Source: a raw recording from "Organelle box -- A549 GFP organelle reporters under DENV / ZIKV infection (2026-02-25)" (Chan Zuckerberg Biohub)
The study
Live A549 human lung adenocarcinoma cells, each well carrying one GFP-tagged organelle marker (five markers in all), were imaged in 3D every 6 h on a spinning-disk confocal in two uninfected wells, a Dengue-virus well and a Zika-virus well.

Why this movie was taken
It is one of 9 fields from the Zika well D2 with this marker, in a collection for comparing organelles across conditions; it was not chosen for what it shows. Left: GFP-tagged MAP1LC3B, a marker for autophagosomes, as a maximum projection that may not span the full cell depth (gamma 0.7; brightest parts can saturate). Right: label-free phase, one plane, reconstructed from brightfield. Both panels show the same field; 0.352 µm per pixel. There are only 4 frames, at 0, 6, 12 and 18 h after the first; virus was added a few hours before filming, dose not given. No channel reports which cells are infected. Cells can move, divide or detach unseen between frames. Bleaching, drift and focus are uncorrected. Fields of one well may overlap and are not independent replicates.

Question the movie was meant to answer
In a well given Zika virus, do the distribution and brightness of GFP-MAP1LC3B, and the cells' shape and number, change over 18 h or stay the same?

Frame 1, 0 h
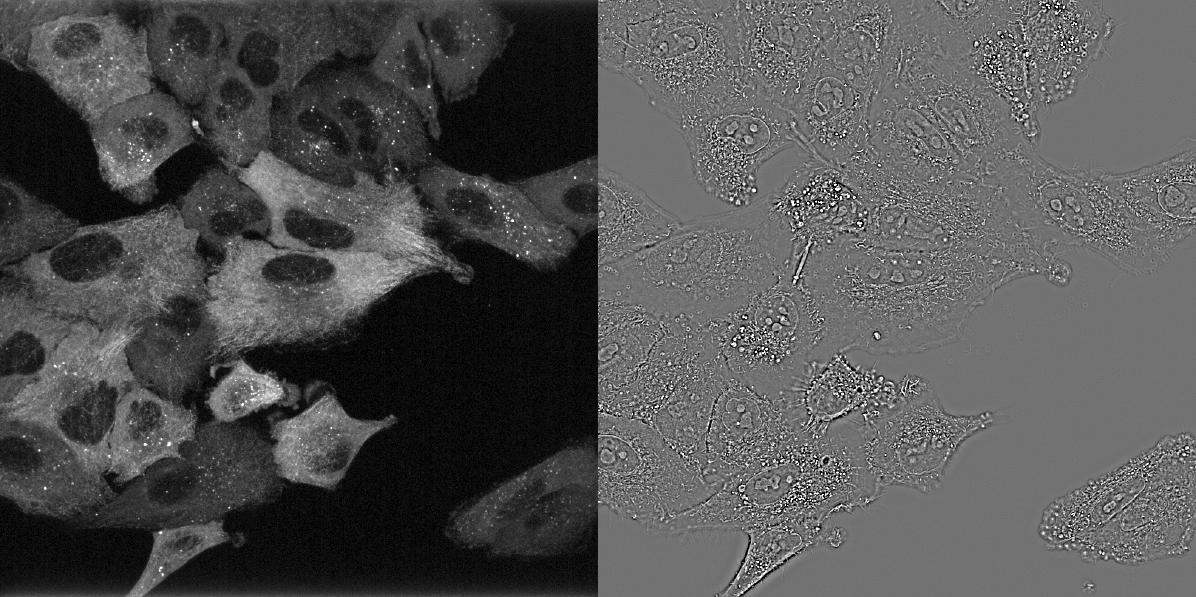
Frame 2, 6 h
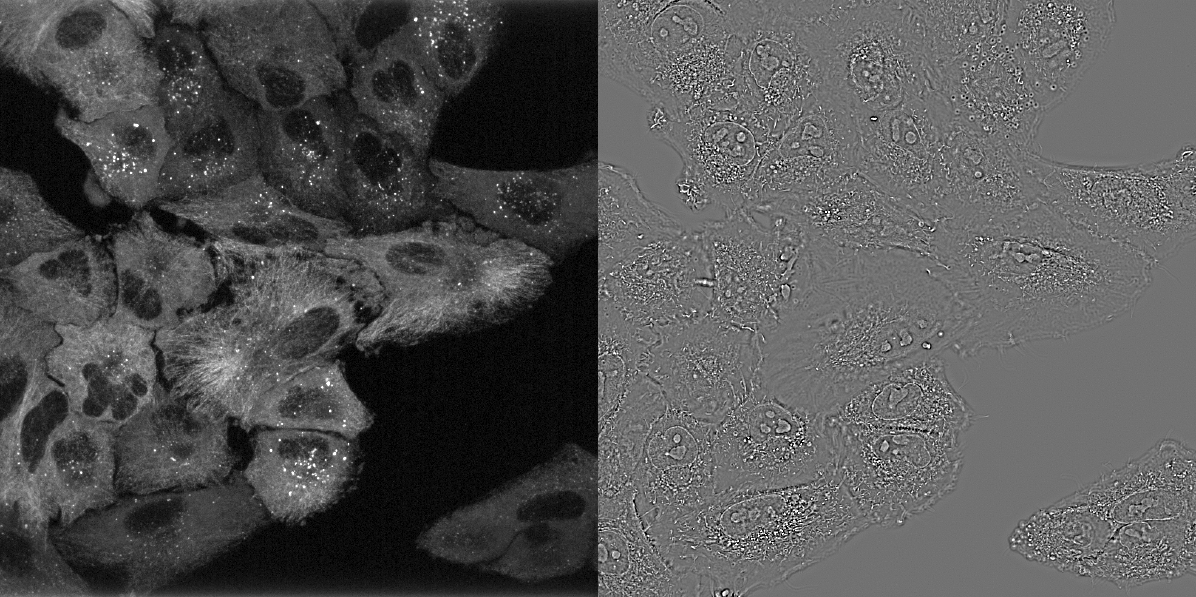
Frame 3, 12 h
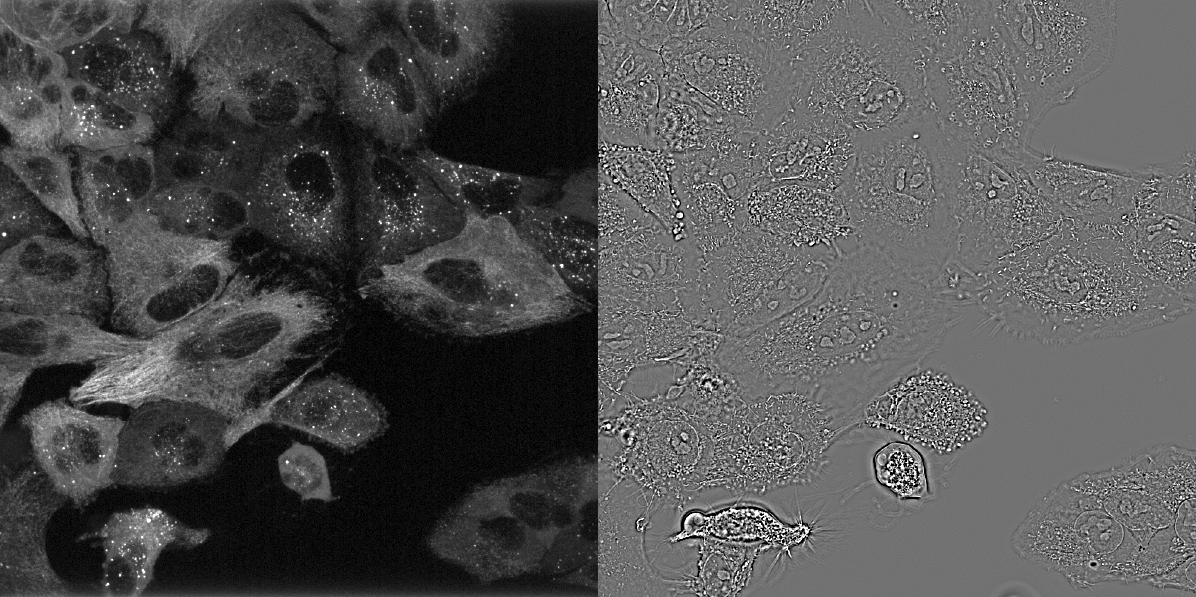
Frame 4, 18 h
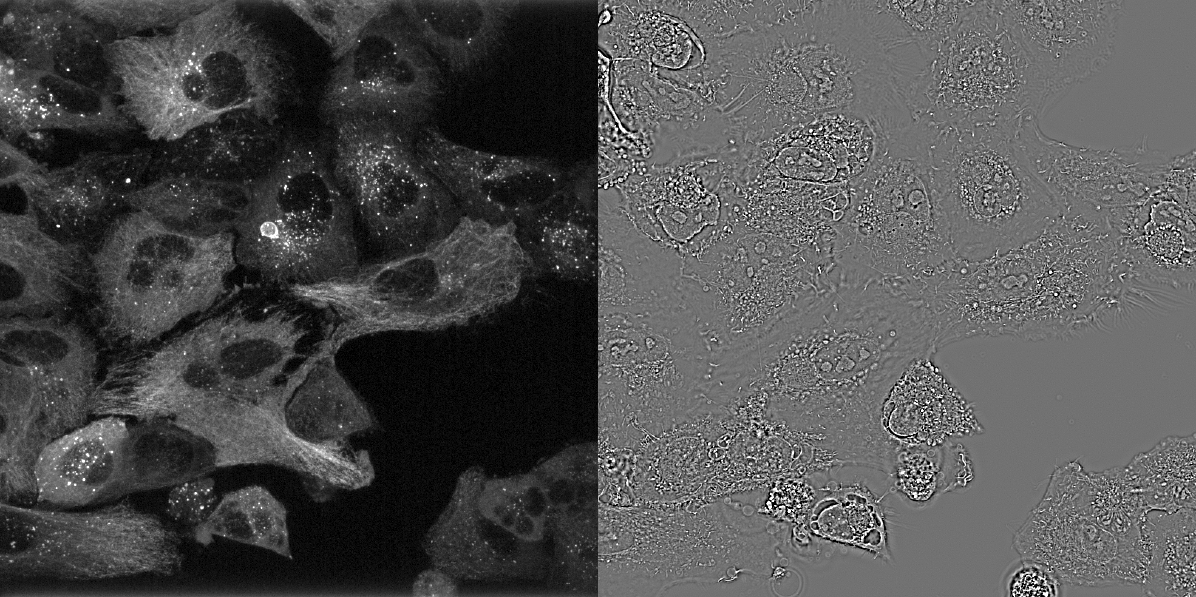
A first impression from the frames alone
Single LC3-rimmed body of about 6 µm appears within 6 h. A bright-rimmed round body with LC3 signal inside sits at the edge of a juxtanuclear punctum cloud. The cell that is probably the same one at 12 h lacks it. It is far larger than a typical autophagosome. LC3 conjugated to a phagosome around a dying neighbour's fragment would fit, since dying cells are present in the field. An LC3-expressing fragment lying on top, a large autolysosome or a collapsed membrane aggregate are alternatives. The interior signal could be engulfed GFP from a neighbour, but GFP should be quenched once the body acidifies, so it would have to be young or non-acidic.

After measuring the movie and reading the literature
One LC3-ringed body beside a nucleus
In a well given Zika virus, one lung cell showed at 18 h a bright ring, about 5 µm wide, of the autophagy protein LC3 around a body that is also visible without fluorescence; smaller, weaker rings turn up in one dengue field and one uninfected field, so nothing ties it to Zika, and what the body is remains untested.

What cannot be tested here comes first: whether the body lies inside the cell, whether it is a phagosome, and whether the cell is infected. What is seen is one body, in one cell, in one frame.

At 18 h that cell carries a bright ring of GFP-LC3 next to its nucleus, at the edge of a cloud of LC3 puncta. The ring is nearly closed, with a fitted diameter of 4.6-4.9 µm; with a thick mass at its lower right the object measures 6.6 µm. Its rim is about 4.8 times and its interior 3 times as bright as the surroundings. What is probably the same cell lacks it at 12 h. The first reader's observation holds.

The label-free panel adds that a dark ring with a granular core lies at the same place, a pattern matched at under 1% of cell positions, though by a test chosen afterwards; plain phase texture there is only at the 90th percentile. Refractile, almost LC3-negative granules have appeared beside it. So LC3 probably surrounds a physical body. A maximum projection could stack objects from different depths but would not by itself make a closed ring with a label-free counterpart.

The best reading is LC3 on a large endolysosomal compartment, most likely a phagosome holding a neighbour's fragment (about 40%). The cell's own enlarged lysosome or autolysosome (28%) and a fragment on its surface (22%) remain open. A simple model says an empty fluorescent shell would give a centre 0.22-0.38 as bright as the rim; 0.56 is observed. So some GFP probably lies inside, which fits engulfed cytoplasm but also a surface fragment.

Specificity is poor. None of five other movies has a ring as large or bright, but two have one smaller ring each: a dengue field, and an uninfected field in which a 2.8 µm ring surrounds a vacuole clear in phase. LC3 rings on vacuoles thus occur in this cell line without virus. The absence elsewhere rests on inspection by eye, because the ring detector ranked the target fifth among false hits. No effect of Zika can be claimed.

No paper comes with the data and none was found. The phenomenon is known: GFP-LC3 coats phagosomes holding apoptotic corpses in fibroblasts and entotic-corpse vacuoles in monensin-treated epithelial cells (PMC5813257), and engulfed particles in a colon epithelial line (PMC10030769). I found no report of it in Zika-exposed A549 cells; that would be a new setting only.

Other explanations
(1) LC3 on an enlarged autolysosome or damaged/swollen endolysosome of the host, with no engulfed neighbour. For: it sits at the edge of the cell's own punctum cloud, and an uninfected cell has an LC3 ring (2.0x surround) around a 2.8 µm phase vacuole. Against: larger, brighter, with granules and interior GFP. About 28%. (2) An LC3-expressing fragment or bleb lying on or indenting the cell. For: interior 0.48 exceeds the 99th percentile of smoothed brightness in that frame (0.37), and interior signal exceeds an empty-shell model. Against: the one clear GFP-filled fragment seen (DENV_7 frame 2, x≈150, y≈384) is without a bright rim and strongly refractile with a dark halo, unlike this. About 22%. (3) Aggregate or virus-induced membrane body. For: thick, partly saturated lower-right mass. Against: hollow closed rim, granular phase content. About 8%. (4) Imaging artefact. Projection can stack two objects at different depths into one, and it can add the shell's caps to the interior, but it does not by itself make a closed ring with a label-free counterpart. About 2%.

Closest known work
PMC5813257 (opened, passages) is nearest: GFP-LC3 is recruited to phagosomes holding apoptotic corpses in live MEFs and needs the ATG16L1 WD40 domain; GFP-LC3 also coats entotic-corpse vacuoles in monensin-treated MCF10A cells. Same: GFP-LC3 around an engulfed body in non-professional phagocytes. Differs: labelled, known cargo, genetics, no flavivirus, not A549. Left as new: only the setting, and only if engulfment were proved. PMC10030769 (opened, passages): GFP-LC3 around engulfed zymosan in live SW480 colon epithelial cells; differs: fungal particles. PMC10356898 (opened, passages): RPE1 cells take up apoptotic bodies through 2-5 µm cups, close to the size here; no LC3 rings in the passages read. PMC8769646 (abstract only): in C. elegans, autophagosomes are recruited to and fuse with corpse phagosomes, an alternative source of an LC3 rim. PMC5977252 (abstract only): more LC3 dots in Zika-infected HUVEC; large rings not mentioned in the abstract.

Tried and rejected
The first blob detector missed the target, so its blanks were discarded. A filled-body detector ranked the target 16th behind cell edges. A ring detector ranked it 5th, behind chance circles of puncta; its list was read by eye and not used as a count, and a weak ring can be missed. It flagged the DENV_7 ring; the uninfected1_3 ring was found by eye and then fitted. Neither ring was seen at the same place in later frames. The first circle fit of the DENV body was mis-centred and is not used. I first held that a projected shell alone explains the interior signal; the shell model went against that and I withdrew it. Phase-visible vacuoles in the neighbouring cell at 18 h showed no LC3 ring at the 3 positions measured, so LC3 rings are not on every vacuole.

